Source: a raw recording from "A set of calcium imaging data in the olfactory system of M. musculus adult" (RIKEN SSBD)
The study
Two-photon GCaMP imaging in living adult mice of sensory neuron cell bodies, their axon terminals in olfactory bulb glomeruli, and mitral/tufted cells. The collection compares activity during nasal airflow (natural breathing, artificial sniffing or continuous flow) and during odors at several dilutions.

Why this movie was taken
It is one trial of an odor series in the olfactory bulb of a tracheotomized mouse. GCaMP3 (brighter when calcium rises) is in mitral/tufted cells; that these are dendrites in glomeruli is inferred. Odor: benzaldehyde 1:100 (inferred from the file label) for 12 s, with artificial sniffing at one cycle per 0.6 s (inferred). Stimulus times were not recorded; onset near 55 s is inferred from sampled trials of the series, so offset would be near 67 s. Both panels show the same 211 x 32 µm strip, 0.66 µm per pixel. Top: gray fluorescence, lightly smoothed. Bottom: dF/F against the 48-53 s mean, blurred 4 µm: black no change, red +30%, yellow +80%, white +150% or more, blue -25%, cyan -50%. 273 frames, 0.103 s apart, each the mean of 3 scans, cover 48.0-75.9 s of an 81 s recording. No motion or bleaching correction; detector offset not subtracted.

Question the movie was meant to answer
Does fluorescence in this strip change around the odor exposure or with the sniff cycle, and if so where, when and in which direction?

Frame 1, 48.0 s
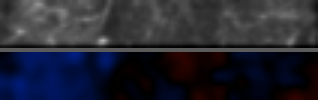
The mitral and tufted cells, the output neurons of the olfactory bulb, receive smell input on apical dendrites that branch into tufts inside glomeruli. Each glomerulus collects axons from sensory neurons sharing one odorant receptor, so the tufts within it share an input. Glutamate from those axons depolarizes the tufts, calcium enters, and GCaMP3 brightens; periglomerular and other local interneurons can restrain or silence the same tufts. In other work, airflow alone can drive rhythmic input, partly because sensory neurons respond to mechanical pressure. The experiment will test how benzaldehyde alters this activity while artificial sniffing keeps airflow regular.

Now, about 7 s before the inferred odor onset, the tufts are at rest or only airflow-driven. Fine, tangled processes form a brighter territory on the left, bounded by a curved process and a darker gap, with dimmer neuropil beyond it; these are probably parts of two or more glomeruli. Calcium in the left territory sits modestly below its own pre-odor average, fairly uniformly, while the rest stays near baseline in weak patches of both signs. Such a shared dip suggests these dendrites fluctuate together before odor, perhaps with the sniff cycle or slower network activity, but one frame cannot separate that from slight tissue movement.

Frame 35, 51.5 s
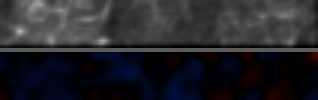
Before the inferred odor onset, the dendrites of the left territory already load and unload calcium with each artificial sniff. GCaMP3 there rises and falls about once per 0.6 s, mostly between 8% below and 5-9% above its pre-odor average, with one larger crest of about 14% near 51.3 s; the average itself barely drifts. The whole territory swings together, and the rhythm stops near the curved process and dark gap. The middle and far-end neuropil vary by only a few percent. That boundary fits tufts of one glomerulus sharing an input, and argues against a change in illumination across the strip.

With no odor expected yet, airflow is the likely drive. In other work, sensory neurons respond to air pressure and pass a breathing rhythm to the bulb (PMC8007577), and two thirds of tufted cells but fewer mitral cells lock their calcium to sniffing (PMC7378796). Tissue movement is a poor explanation: the processes do not shift sideways with the rhythm, and a focus change should also reach the neuropil next door. Inhibition that waxes and wanes with the sniff could still help shape the swings.

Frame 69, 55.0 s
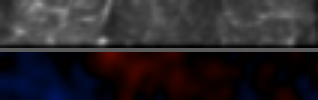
The mitral and tufted dendrites are still in their resting, airflow-driven state as the inferred odor onset arrives, with no response yet. The left territory keeps its rhythm of one swing per 0.6 s, from about 10% below to 7% above its pre-odor average, and its mean sits only about 2% low. Its crests and troughs keep the same timing from sniff to sniff, as expected if airflow at a fixed phase sets the input.

The middle and far-end neuropil stay within about 4-5% of baseline and show no comparable rhythm, so their receptor types probably respond little to airflow alone, or local inhibition cancels that input. The middle neuropil is about 4% up at 55.0 s, but it reached the same level near 53.7 s, so the rise cannot be credited to benzaldehyde. Odor delivery, receptor signaling and GCaMP3 would also add delay. A real response should exceed these swings and outlast a sniff.

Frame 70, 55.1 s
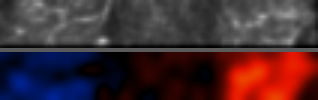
The dendrites at the far end of the strip from the curved process suddenly fill with calcium together, probably the start of the benzaldehyde response. In one frame step, about 0.1 s, GCaMP3 there goes from baseline to roughly 20-40% above it, far beyond the earlier swings. The same fine processes brighten in place along with the neuropil between them, so movement is a poor explanation. The rise is steep at the border with the dimmer middle neuropil and spares a dark corner on the far side, as expected if tufts of one glomerulus receive a synchronous burst of sensory glutamate.

The far-end tuft had shown almost no sniff rhythm, so this is not an ordinary airflow swing. The left territory is about 6% low, within its usual sniff trough, so inhibition is not shown; its receptor input probably responds little so far. If odor drives this rise, benzaldehyde reached the nose slightly before 55.1 s. Persistence must decide.

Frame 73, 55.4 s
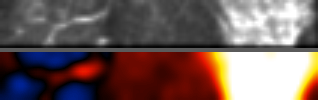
The dendrites of the far-end glomerulus load with calcium together, as strong, shared sensory excitation would produce. GCaMP3 climbs from roughly 30% above baseline at 55.1 s to about 120% at 55.2 s, then passes the +150% display limit across most of the tuft by 55.4 s, hiding any plateau. The border stays steep and nearly fixed, with slanting strands brightening along it, so the tuft intensifies rather than passing activity to its neighbours. Less than one sniff has elapsed, yet this tuft had barely varied with earlier sniffs; odor drive is therefore likely.

The middle neuropil rises weakly and later, to about 13% by 55.4 s and evenly across its width, which favours slight excitation over light spilling from the bright glomerulus. Within the left territory, one branched process gains about 40-50% at 55.2 s, one frame after the far-end rise began, while the tissue around it stays near its usual sniff trough. The territory does not shift sideways at that step, so this process is probably a dendrite excited by the odor. Its timing suggests a cell that shares input with the far-end glomerulus and passes through, though its connections are not visible.

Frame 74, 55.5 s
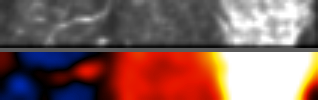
The dendrites of the middle neuropil now join the response, probably as a second glomerulus with its own, later and weaker sensory input. In about 0.1 s, GCaMP3 there climbs from roughly 13% above baseline to about 30%, nearly everywhere at once. The rise is about as strong near the left territory as near the bright glomerulus, and it ends abruptly at the dark gap. Light spilling from the bright tuft should instead fade with distance, so it is unlikely to be the main cause.

The step comes about 0.4 s after the far-end rise. In other work, onset latencies are specific to each glomerulus (PMC6397951); a less sensitive receptor type would probably be recruited later. Spread through local circuits is less likely given the uniform onset. The far-end tuft stays beyond the display limit. In the left territory, the branched process stays bright and the tissue around it little changed, so selective inhibition is still unproven.

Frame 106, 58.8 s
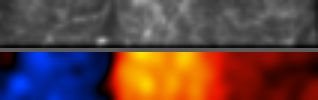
The two responding glomeruli now part ways: the far-end dendrites shut down while the middle ones start to pulse with the sniff. The far-end tuft exceeds the display limit until about 56.4 s, then falls from roughly 115% above baseline at 57.1 s to about 60% at 57.6 s and 14% by 58.8 s, halving about every 0.5 s. That is slower than GCaMP3's own decay elsewhere, about 0.15-0.2 s (PMC4429559, PMC4630588), so calcium entry wanes, or calcium clears, over about a second. The middle glomerulus crests near 90% at 56.2 and 56.8 s, sinks by 25-30 points between sniffs, and settles to swings of about 45-70%. Each sniff thus renews its drive and odor is still present, making receptor-neuron adaptation, spike failure under strong drive, or local inhibition likelier causes of the far-end shutdown than odor ending.

The branched process in the left territory returns to baseline by about 57.4 s as the far-end tuft declines, which again links the two. The territory as a whole sinks about 10% low and its sniff swing shrinks from about 7% either way to about 2%. Loss of both tone and rhythm fits inhibition from the active glomeruli; in other work such tuft suppression persists when inhibition of sensory terminals is blocked (PMC8578712).

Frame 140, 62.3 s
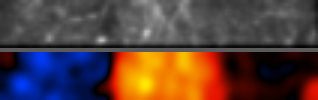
The middle glomerulus's dendrites take a fresh dose of calcium with every sniff while the far-end tuft returns to rest, so the two now encode the odor as sustained and transient responses. GCaMP3 in the middle territory swings between about 40-45% and 60-65% above baseline once per 0.6 s, around a mean near 53%. Before odor this territory had no clear sniff rhythm, so the pulses probably reflect benzaldehyde drawn in with each artificial sniff rather than airflow alone. Its crests follow those of the left territory's weak remaining rhythm by about 0.15 s, as different receptor inputs with different delays would produce.

The far-end tuft slides from about 14% to near baseline, much slower than its earlier fall, which suggests weak leftover input or slow calcium clearance. The corner beyond it pulses at the sniff rate around 10-15%, so it is probably the edge of another odor-driven glomerulus.

The left territory stays about 10% low, and its swing remains only about 2% either way, less than a third of its resting size. Airflow continues, as the middle pulses show, so its airflow response is probably being suppressed rather than unfed.

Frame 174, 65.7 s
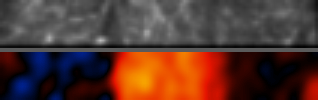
The middle glomerulus's dendrites still follow each sniff but slowly lose calcium, probably as their receptor neurons adapt or local inhibition builds. Averaged over sniffs, GCaMP3 there slips from about 53% above baseline to about 45% by 65.7 s, while swings of about 8% either way continue and its borders stay put. Each trough is followed by a full new crest, so fresh drive still arrives and odor is probably still being inhaled, consistent with the inferred offset near 67 s. In other work, weaker glomerular responses after a prolonged odor traced to the sensory neurons rather than to bulb circuits (PMC4585128).

The left territory recovers only slightly, from about 10% to 6-7% low on average, and its sniff swing grows from about 2% to 3% either way. Both changes fit slowly waning suppression. The far-end tuft stays at rest within a few percent. The corner beyond it keeps pulsing at the sniff rate, with its mean creeping from about 15% to 20%.

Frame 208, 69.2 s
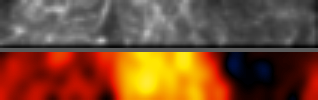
The middle glomerulus and the left territory gain calcium together near the inferred odor offset, the opposite of what simple loss of odor drive would produce. The middle dendrites keep pulsing between about 40% and 58% above baseline until 67.1 s, then overshoot to 69% at 67.2 s, 78% at 67.3 s and 84% at 67.9 s. The left territory departs at almost the same moment, from 5% low at 67.2 s to 16% high at 67.4 s; the corner beyond the far-end tuft also jumps. The turn comes about 12.1 s after the far-end tuft first responded, matching the 12 s exposure.

Afterwards the left territory again swings strongly with each sniff, around a mean near 17%, while the middle swings shrink to about 2% either way by 69 s. Release from local inhibition could explain the return of the left rhythm. A receptor-neuron off-response, or an airflow change as the odor valve switches, could also contribute; in other work some interneurons around glomeruli fire at odor offset (PMC3578271). The far-end tuft stays at rest, which argues against brighter illumination everywhere, and the left processes brighten without clearly gaining contrast, so a focus shift is unlikely to be the main cause.

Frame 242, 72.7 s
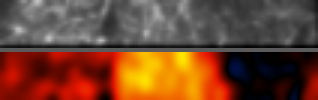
The middle glomerulus's dendrites remain loaded with calcium past the inferred odor offset but no longer follow the sniff. GCaMP3 there falls from about 70-75% above baseline to about 62% by 70.0 s, then holds level with swings of only 1-2% either way, where the odor had produced about 9%. The sensor is not at its ceiling, since these dendrites had crested above 90% earlier, and it would have lost the signal long ago, so calcium is probably still entering steadily. Vapor re-inhaled with each sniff should keep the pulses. Slow excitation within the glomerulus, or odor held in the mucosa that keeps its receptor neurons firing, fits a steady level better.

Airflow itself continues, because the left territory swings about 7% either way once per 0.6 s, around a mean near 18%. It has regained its resting rhythm at a higher calcium level, as rebound from suppression or stronger airflow-driven input could produce. The two territories therefore differ in pattern as well as size, which argues against one common drive holding both up.

The far-end tuft stays near rest, with small, shifting dips too weak to show inhibition.

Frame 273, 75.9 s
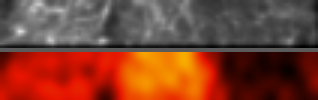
The left territory and the middle glomerulus stay elevated in different ways: one pulses with airflow, the other holds nearly steady. Calcium in the left territory swings between about 10% and 35% above its pre-odor average with each sniff, and its mean edges up to about 24%, above its pre-odor level; the swing, about 8-9% either way, is slightly larger than before odor. This fits renewed airflow-driven input with some rebound from suppression. The middle tuft holds at 60-70% without a clear sniff rhythm until 75.4 s, then falls to about 51% by 75.8 s.

As the middle falls, the far-end tuft rises to about 12% at 75.5 s and is still about 6% up at the end. This small, brief event exceeds its resting swings. Opposite changes in neighbouring glomeruli suggest a change in airflow or in the network rather than illumination, but its cause is not shown. The corner beyond stays near 18-20% before dipping.

Overall, one glomerulus responded briefly, a second pulsed with the odor-laden sniffs and then stayed steadily elevated about 9 s past the inferred offset, and the left territory lost and regained its airflow rhythm.

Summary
Mitral and tufted cell dendrites branch inside glomeruli, where glutamate from sensory axons sharing one receptor opens calcium entry and GCaMP3 brightens; local interneurons can restrain them. Before odor, the left territory swings about 7% either way with each 0.6 s sniff, while the rest is quiet. At 55.1 s the far-end tuft fills with calcium, passes +150% by 55.4 s, falls from about 56.5 s with a half-time near 0.5 s and nears rest by 62.3 s. One branched process inside the left territory follows the same time course. The middle neuropil steps up at 55.5 s, crests near 90% at 56.2-56.8 s, then pulses with each sniff around a mean of about 45-55%. Meanwhile the left territory sinks about 10% and loses most of its rhythm. At 67.2-67.3 s the middle and left territories rise together. The left then regains its rhythm around a mean of 17-24%, while the middle holds a nearly unmodulated 60-65% until it slips near 75.5 s. Steep, stable borders fit separate glomeruli with their own inputs, though receptor identity is not shown.

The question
Yes, to both parts. Around the inferred odor exposure, fluorescence rises at the far end from 55.1 s (transient) and in the middle from 55.5 s (sustained), and falls in most of the left territory from about 57 s until 67 s. Near offset the middle and left rise. Fluorescence also follows the sniff cycle, in places that change with odor: in the left territory before odor, in the middle (and the far corner) during it, and again in the left afterwards; the middle crests come about 0.15 s after the left ones. The far-end tuft shows almost no sniff rhythm at rest. Three repeat trials of the same strip show the same sequence, with the offset step 12.1-12.3 s after the far-end onset even when the onset itself shifts, which matches the 12 s exposure. Without recorded stimulus times or a blank trial, the link to benzaldehyde still rests on this timing, and the sniff link on the 0.6 s period.

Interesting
1. Odor appears to hand the sniff rhythm from one glomerulus to its neighbour. The left territory's airflow rhythm drops to about a third as its calcium falls, while the middle, unmodulated before, pulses by about 9% either way. Lateral inhibition of an airflow-sensitive glomerulus is likely. I am confident of the pattern, less of the cause. Test: record sniff pressure, image sensory terminals in the same glomeruli and block GABA receptors locally.

2. The middle glomerulus stays about 60-65% high for about 8 s after offset, without its sniff rhythm although airflow continues. That is hard to explain by vapor re-inhaled with each sniff, and favours slow excitation within the glomerulus or odor held in the mucosa. Test: measure odor concentration at the nose, vary odor duration, stop the airflow after offset and image sensory terminals.

3. The earlier, stronger glomerulus is transient while the later, weaker one is sustained. A sensitive receptor type may adapt or its neurons fail to spike under strong odor, or local inhibition may cut the tuft off. The contrast repeats across trials, but its cause is unknown. Test: trials across dilutions with terminals and dendrites imaged together. The branched process that follows the far-end tuft through the left territory could be traced by labelling single cells.

